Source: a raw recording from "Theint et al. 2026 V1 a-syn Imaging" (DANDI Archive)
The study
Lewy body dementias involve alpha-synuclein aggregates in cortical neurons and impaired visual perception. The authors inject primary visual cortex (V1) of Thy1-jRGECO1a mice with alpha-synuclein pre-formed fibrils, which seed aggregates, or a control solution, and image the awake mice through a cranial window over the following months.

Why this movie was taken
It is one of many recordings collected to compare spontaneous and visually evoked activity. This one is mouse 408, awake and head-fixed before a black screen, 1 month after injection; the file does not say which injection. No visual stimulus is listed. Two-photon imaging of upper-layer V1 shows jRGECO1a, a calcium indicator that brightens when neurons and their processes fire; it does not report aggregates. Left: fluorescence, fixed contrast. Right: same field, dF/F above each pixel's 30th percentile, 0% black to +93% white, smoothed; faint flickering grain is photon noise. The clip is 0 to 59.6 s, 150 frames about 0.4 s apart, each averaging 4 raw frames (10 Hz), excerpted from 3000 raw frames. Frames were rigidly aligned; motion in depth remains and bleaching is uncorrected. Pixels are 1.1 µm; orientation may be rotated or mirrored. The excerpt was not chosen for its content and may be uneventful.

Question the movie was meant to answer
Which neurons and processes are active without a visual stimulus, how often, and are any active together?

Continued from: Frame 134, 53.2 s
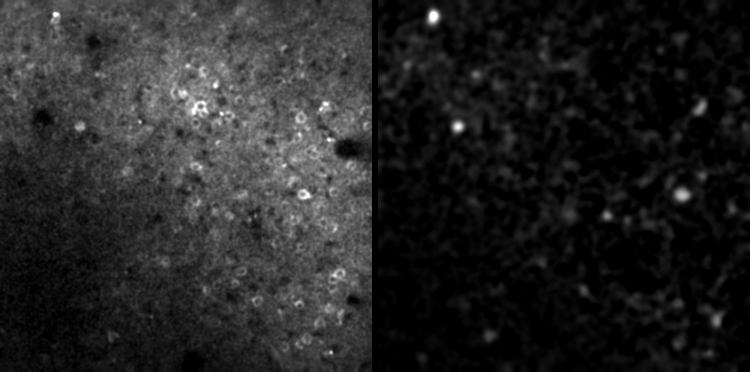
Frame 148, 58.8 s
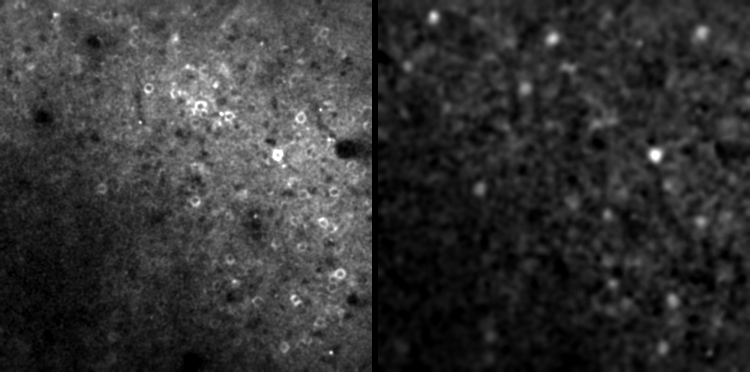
Individual neurons keep firing in turn as neuropil stays low at 53.6–54.8 s, falls below baseline almost everywhere at 56.0 s, then stays raised from 56.8 s and is highest at 58.8 s. The anatomy remains in its shifted plane.

The soma nearer the large presumed vessel, active at 49.2–50.0 s and 52.8–53.6 s, is nearly quiet by 54.0 s. It is strong again at 55.2–55.6 s and leaves a weak signal at 56.0 s despite the neuropil low, with its ring still visible. Three bursts with similar peaks in one plane make repeated firing likely. Its earlier partner does not join this time. A lower soma, bright at 50.8–51.2 s and moderately up at 54.0 s, is intense at 54.8–55.2 s and gone by 56.0 s, so the two overlap without sharing a time course. The upper-edge body stays bright almost throughout 52.8–55.6 s, too long for one burst; it may be firing steadily or newly in the plane.

At 57.2–57.6 s three separated sources, on the left, near the top and low in the field, are strong together. At 58.0 s a neuron just above the large vessel brightens briefly and is quiet by 58.8 s, with its ring visible before and after.

The strongest soma at 58.8 s lies between the cluster and that vessel. It rises within one frame as neuropil rises, as shared drive could produce.

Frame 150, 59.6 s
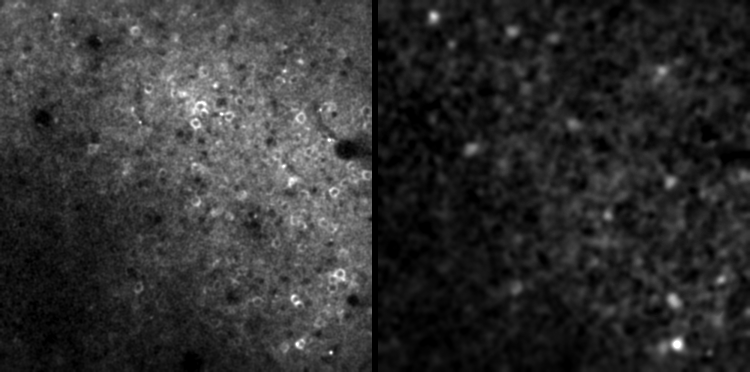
Individual neurons keep handing over activity as the clip ends, while neuropil stays raised at 59.2 s and eases by 59.6 s. The strongest soma at 58.8 s falls to about half by 59.2 s, with its ring still in place, and is nearly gone by 59.6 s, a plausible burst followed by calcium clearance.

A soma left of the central cluster builds from 58.4 s, peaks at 59.2 s and is weak by 59.6 s. The lower soma that was intense at 50.8 and 54.8–55.2 s is faintly up at 59.2 s and strongest at 59.6 s, its third strong response in nine seconds. These staggered courses favour individual firing.

Overall, spontaneous activity is sparse and mostly asynchronous until about 49 s, with a few cells firing repeatedly and occasional moments when many rise together. From 49.2 to 52.8 s the population is far busier, as the plane also shifts and stays shifted. A compact pair rose together many times, the 11.6 s trio recurred at 51.6 s, and a pair right of centre recurred within four seconds. These are candidate ensembles, but one minute is too short to confirm them.

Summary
Excitatory neurons in upper-layer V1 fire spontaneously, presumably through recurrent, thalamic and arousal-related input. Spikes admit calcium, jRGECO1a brightens, and extrusion restores baseline quickly: the signal halves in about 110–180 ms in this type of mouse (PMC6181368), and isolated responses here typically keep under 40% of their peak one frame later. For most of the clip scattered somata take turns. One neuron just below the large presumed vessel fires at 6.0–6.4, 8.4–10.0, 39.6, 41.6, 42.8–43.6 and 46.0–46.4 s. Another, about 60 µm away, fires at 2.4 and 15.2–17.6 s. A third, right of centre, responds at 49.2–50.0, 52.8–53.6 and 55.2–56.0 s.

Neuropil rises and falls repeatedly, by up to about 15%. Small puncta that do not respond to calcium keep their brightness, and dark unlabelled structures barely change, so these swings are probably mostly shared synaptic and axonal activity; a small contribution from depth movement remains possible. The state changes at 49.2–52.8 s: many more neurons fire in surges at 49.6–50.0, 51.6 and 52.8 s, while the imaged plane shifts and stays shifted.

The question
Which are active: scattered somata, mostly on the better-expressing side, plus a few compact bodies. Activity in individual processes is unresolved; the elongated edge structure, active at 0.4–0.8, 11.6, 28.4 and 51.6 s, is a candidate. How often: most sites respond in only one or two frames, while a few cells fire three to six times in the minute; these are minimum counts, and the late plane shift changes which cells can be seen. Together: some are. A compact body below the central cluster and a small body in the smaller dark gap rise together at 8.0–8.4, 19.6–20.4, 22.0–22.8, 26.0, 29.2, 39.2 and 54.0–54.8 s, well beyond chance alignment. The three strongest sources at 11.6 s recur together at 51.6 s, and a pair right of centre fires together at 49.2–49.6 and 52.8 s. Ensembles are known in spontaneous mouse visual cortex activity (PMC8376248), but one minute cannot confirm these. Injection effects cannot be judged.

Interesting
First, the compact pair rises mainly when neuropil is low, the opposite of what arousal-driven recruitment would predict. They may be cells favoured in quiet periods, or bodies that a slight depth shift brings into view. I am fairly sure they rise together and unsure why. Volumetric imaging with a calcium-independent marker would separate these.

Second, compact bright puncta near the central cluster and the large vessel persist throughout with little dF/F. In other work jRGECO1a accumulates in lysosomes as poorly responsive puncta (PMC4846379), including in Thy1 lines (PMC6181368), so these are probably indicator deposits; autofluorescent lipofuscin is another possibility. Lysosomal staining and imaging of indicator-negative tissue would separate these.

Third, the busiest seconds coincide with the plane shift. A bout of movement with arousal could cause both, although new cells entering the plane must add to the count. Confidence is moderate: the 51.6 and 52.8 s surges rise and fall within about a frame, which a lasting shift cannot do. Depth-corrected imaging with pupil and running records would test it.

